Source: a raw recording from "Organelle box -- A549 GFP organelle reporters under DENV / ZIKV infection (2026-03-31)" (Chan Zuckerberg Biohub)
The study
Live A549 human lung adenocarcinoma cells, each well carrying one GFP-tagged organelle marker, were imaged in 3D every 6 h on a spinning-disk confocal. Conditions were two uninfected wells, one Dengue-virus well and one Zika-virus well per marker. The collection allows organelles and cell state to be compared across conditions.

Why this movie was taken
It is one of 17 uninfected control fields for this marker (wells A2 and B2); this one is from well A2. No virus was added. Left, in grey: GFP-tagged TOMM20, marking the mitochondrial outer membrane, as a maximum projection that may not span the full cell depth (reduced in size, gamma 0.7, fixed contrast; brightest parts can saturate). Right: label-free phase reconstructed from brightfield, a single plane of the same field. There is no separate nuclear or membrane channel. Scale 0.352 µm per pixel. Only four frames, at 0, 6, 12 and 18 h after the first, so cells may move, divide or detach unseen between frames. Bleaching, drift and focus are uncorrected. Fields of one well may overlap and are not independent replicates. The field was not chosen for any event and may be uneventful.

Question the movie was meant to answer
Without virus, do the distribution, shape or brightness of the mitochondrial marker, and the number, shape or arrangement of the cells, change over 18 h, and if so how?

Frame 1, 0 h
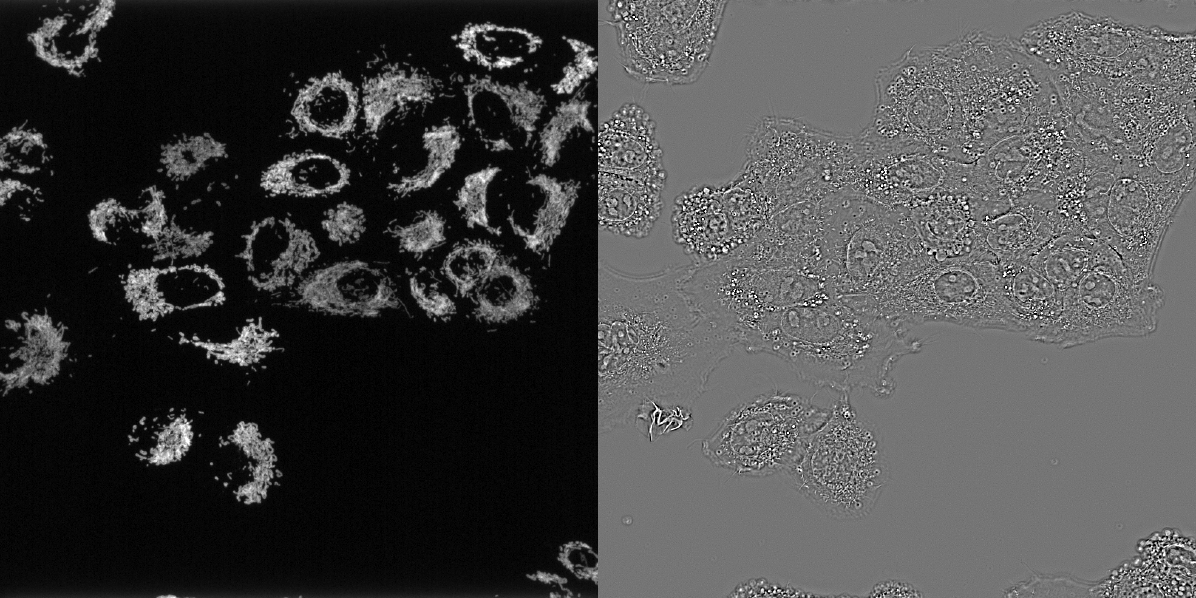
These A549 cells are lung carcinoma epithelium growing as a cohesive island with open substrate around it, plus a few small groups and outlying cells. TOMM20 is a receptor of the outer-membrane TOM complex, which takes in nuclear-encoded proteins, so the tag outlines mitochondria whether or not they are respiring well. In cells generally, fission by Drp1, fusion by mitofusins and OPA1, and motor transport along microtubules set the shape and position of the network. Flaviviruses can disturb this balance, and this uninfected field shows how much it varies over 18 h without virus.

At the start the cells look healthy. They are spread and attached, with clear nuclei and nucleoli, and thin lamellae at the island's free edges. Their mitochondria gather around the nucleus as full rings or one-sided crescents, leaving the outer cytoplasm nearly empty, probably because microtubules converge near the nucleus. Most are short rods and tubules; some cells carry finer, denser filaments and others plumper, separate pieces. Brightness also differs between neighbours, which could reflect tag expression, mitochondrial mass or cell thickness. Many cells hold refractile granules, possibly lipid droplets or lamellar bodies. No cell is clearly in mitosis, and the open space leaves room to spread, migrate and divide.

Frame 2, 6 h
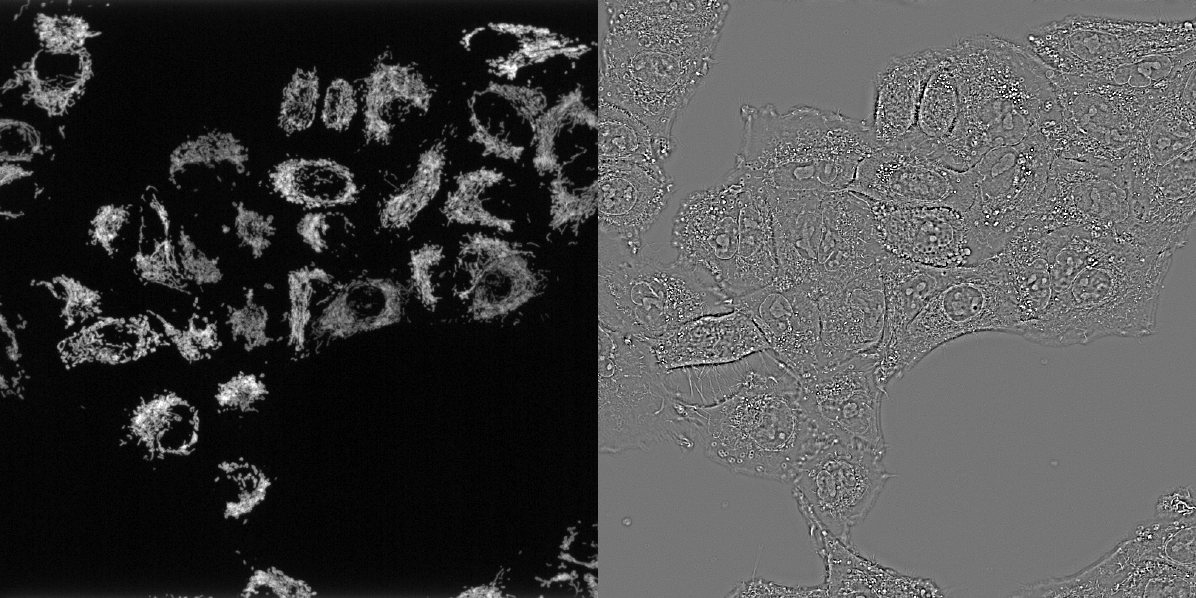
The island has become more connected and has probably gained cells. At its upper edge, one cell with a ring of mitochondria has been replaced by two small, compact, similar-looking neighbours side by side, each with its own mitochondria. They are most likely recent daughters sharing out the mother's network, though mitosis itself fell between frames.

Below, the pair that was nearly separate has joined the island, and a narrow cell bridge now reaches the group beyond. The smooth concave margin alongside suggests contractile tension along the free edge. One compact cell at the left has thin, straight fibres running from its border toward the cell below, probably retraction fibres left as it pulled back.

Mitochondria stay perinuclear, but their arrangement follows the new cell shapes: one elongated cell carries a parallel bundle and another long, thin filaments, probably aligned on microtubules. More fusion could also lengthen them. Neighbours keep short rods, and brightness shows no clear field-wide change, so this looks like cell-by-cell remodelling.

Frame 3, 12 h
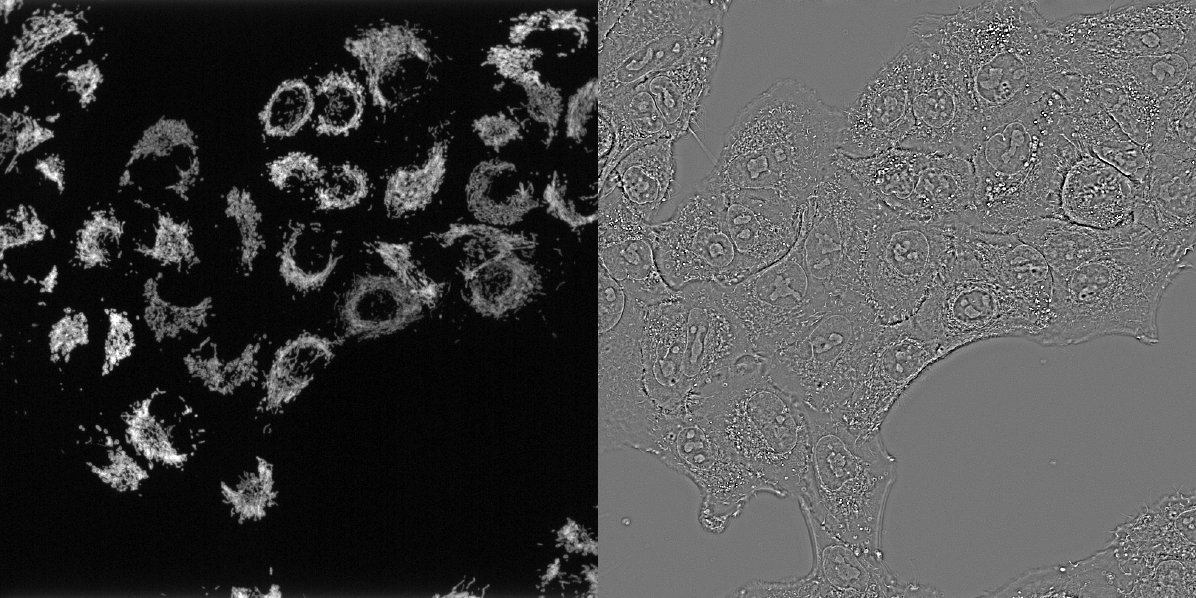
The island is gaining cells and closing its internal gaps. The pair near the upper edge has spread, and each cell now has a round nucleus within a full mitochondrial ring, which strengthens their reading as daughters. Just below, one oval ring has given way to two adjacent cells with facing crescents, most likely another division completed unseen. At the left, two side-by-side nuclei with separate mitochondrial clusters lie where the compact cell was, so its retraction fibres may have marked rounding for mitosis rather than simple withdrawal.

One cell toward the right of the island may be caught near mitosis itself. It has rounded inside a sharp border with fine fibres at one side, its smooth nuclear outline and nucleoli are gone, and short dense bars, possibly condensing chromosomes, lie across its centre inside a dim arc of mitochondria. Without a DNA marker this stays probable; another compact cell of 6 h, in mid-island, kept its nucleoli and has simply flattened.

The gap the fibres crossed is filled, the left-hand group meets the island, and the smooth concave margin persists.

The long-filament cell of 6 h, recognisable beside its partner, now holds a compact cluster of shorter rods, so elongation can reverse within 6 h. Cells along the concave edge still carry filaments and bundled strands, so the change is local. TOMM20 brightness shows no clear field-wide trend.

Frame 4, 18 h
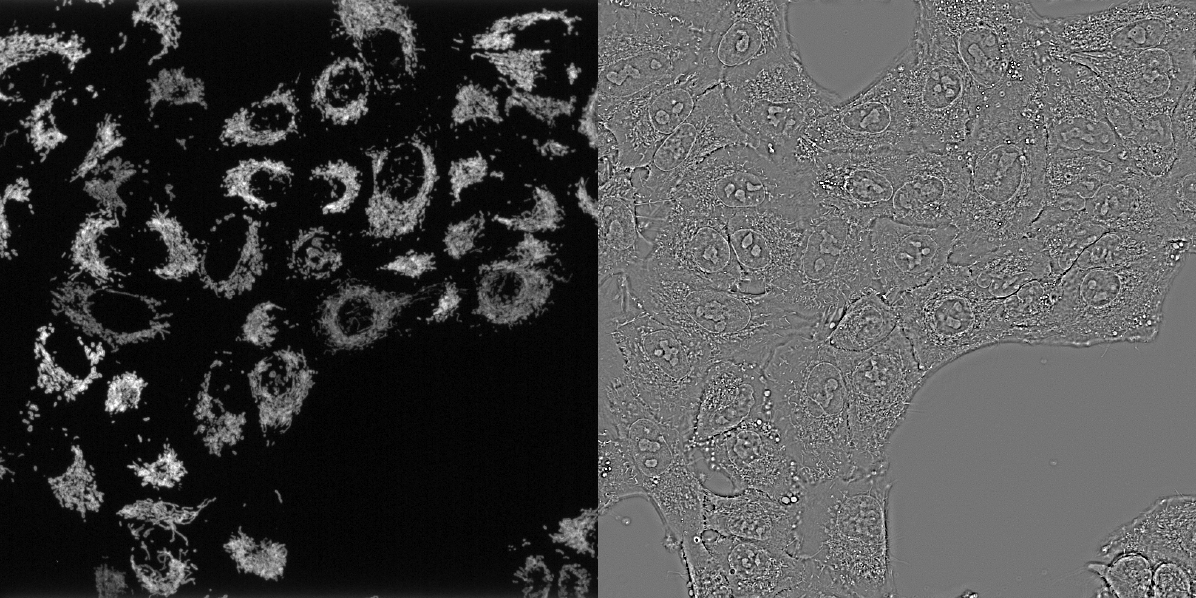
The island continues to fill open space by spreading and probably by proliferation; cells now cover about 78% of the field, against 58% at the start. Its upper gap has shrunk to a rounded pocket, and the narrow bridge below has broadened into a sheet of several cells, while the smooth concave edge persists. In the separate lower-right group, two small rounded cells now sit pressed together, each with its own little mitochondrial ring, most likely daughters of an unseen division. Where the tightly rounded cell stood at 12 h, the rounded border is gone and several nuclei with separate small mitochondrial clusters crowd together, which would fit a division, though they cannot be traced to it.

The two upper daughters have moved apart, from about 19 to 30 µm. One keeps a near-complete ring while the other's mitochondria have become more one-sided, so perinuclear layout can change as cells polarise and move. At the left, a probable earlier pair has also separated, both still with bright, plump mitochondria; their presumed mother was only average in brightness at 6 h, so this level was not simply handed down. A broad neighbour carries thin tubules around a large nuclear gap, and a cell near the bottom shows long filaments.

Over 18 h without virus, the culture becomes more crowded, and mitochondria stay mostly perinuclear, with variable shapes and no clear field-wide trend in TOMM20 brightness or fragmentation.

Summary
These uninfected A549 cells form an adherent epithelial island that expands by spreading, making contacts and probably dividing. TOMM20 marks the mitochondrial outer membrane. The network gathers around each nucleus as rings or crescents, probably held there by microtubule-based transport and reshaped by fission and fusion.

At 0 h the island has internal gaps and outlying groups, and many cells are rich in refractile granules. By 6 h a ring-bearing cell at the upper edge has been replaced by two compact neighbours. A thin cell bridge links the lower pair to cells beyond, and some mitochondria lie in long filaments or a parallel bundle. By 12 h the left-hand gap has closed, a second likely daughter pair has facing crescents, and one rounded cell without visible nucleoli may be entering mitosis. By 18 h the bridge is a multicellular sheet, the upper opening is a rounded pocket, and two small round cells sit together at lower right, probably new daughters. No separation into two cells was caught in the act.

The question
The cells change clearly. Mitochondrial clusters, counted by eye, rise from about 30 to between 45 and 50 over 18 h, and covered area rises from about 58 to 78% of the field. Division probably contributes, but migration across the field edge does too. Mitochondria change cell by cell: rings become crescents, and one cell's long filaments at 6 h give way to shorter rods by 12 h, while others keep or gain filaments. They remain mainly perinuclear. Mean TOMM20 intensity within mitochondria varies by only about 2%, and local alignment of the network stays level, so neither shows a field-wide shift; fragmentation was judged only by eye.

The movie answers the question partly. The 0 and 18 h frames settle the arrangement, but 6 h gaps, projection and uncorrected bleaching or focus limit brightness and shape. One field cannot represent the condition.

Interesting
1. Strongly refractile granules thin out gradually: per covered area they fall by about a quarter by 6 h and nearly half by 18 h, most plainly in compact cells that flatten. Part of this is dilution as cells spread, since total counts fall only about a quarter to a third. Two other uninfected fields also drop over the first 6 h but partly recover, so the later decline is not general. Cells may be consuming lipid droplets or redistributing lamellar bodies, and flattening or focus could also contribute. Lipid-droplet and lamellar-body dyes with full z-stacks would test this.

2. Two neighbouring cells near the concave edge keep fine networks about 30% dimmer than the field through all four frames, so TOMM20 level can be stable within a cell. Inheritance is less clear: the upper daughters match each other closely at 12 and 18 h, but the left-hand pair is brighter than its presumed mother. Confidence is moderate for persistence and low for inheritance. Tracking lineages every few minutes with a second mitochondrial dye would separate mass from expression.

3. The free edge stays smooth and concave from 6 to 18 h as the bridge beside it widens. In cultured epithelial sheets, concave edges favour continuous actomyosin cables (PMC4510701), and one may span this edge, though that is a guess here. Actin and myosin imaging, laser cutting or myosin inhibition would test it.

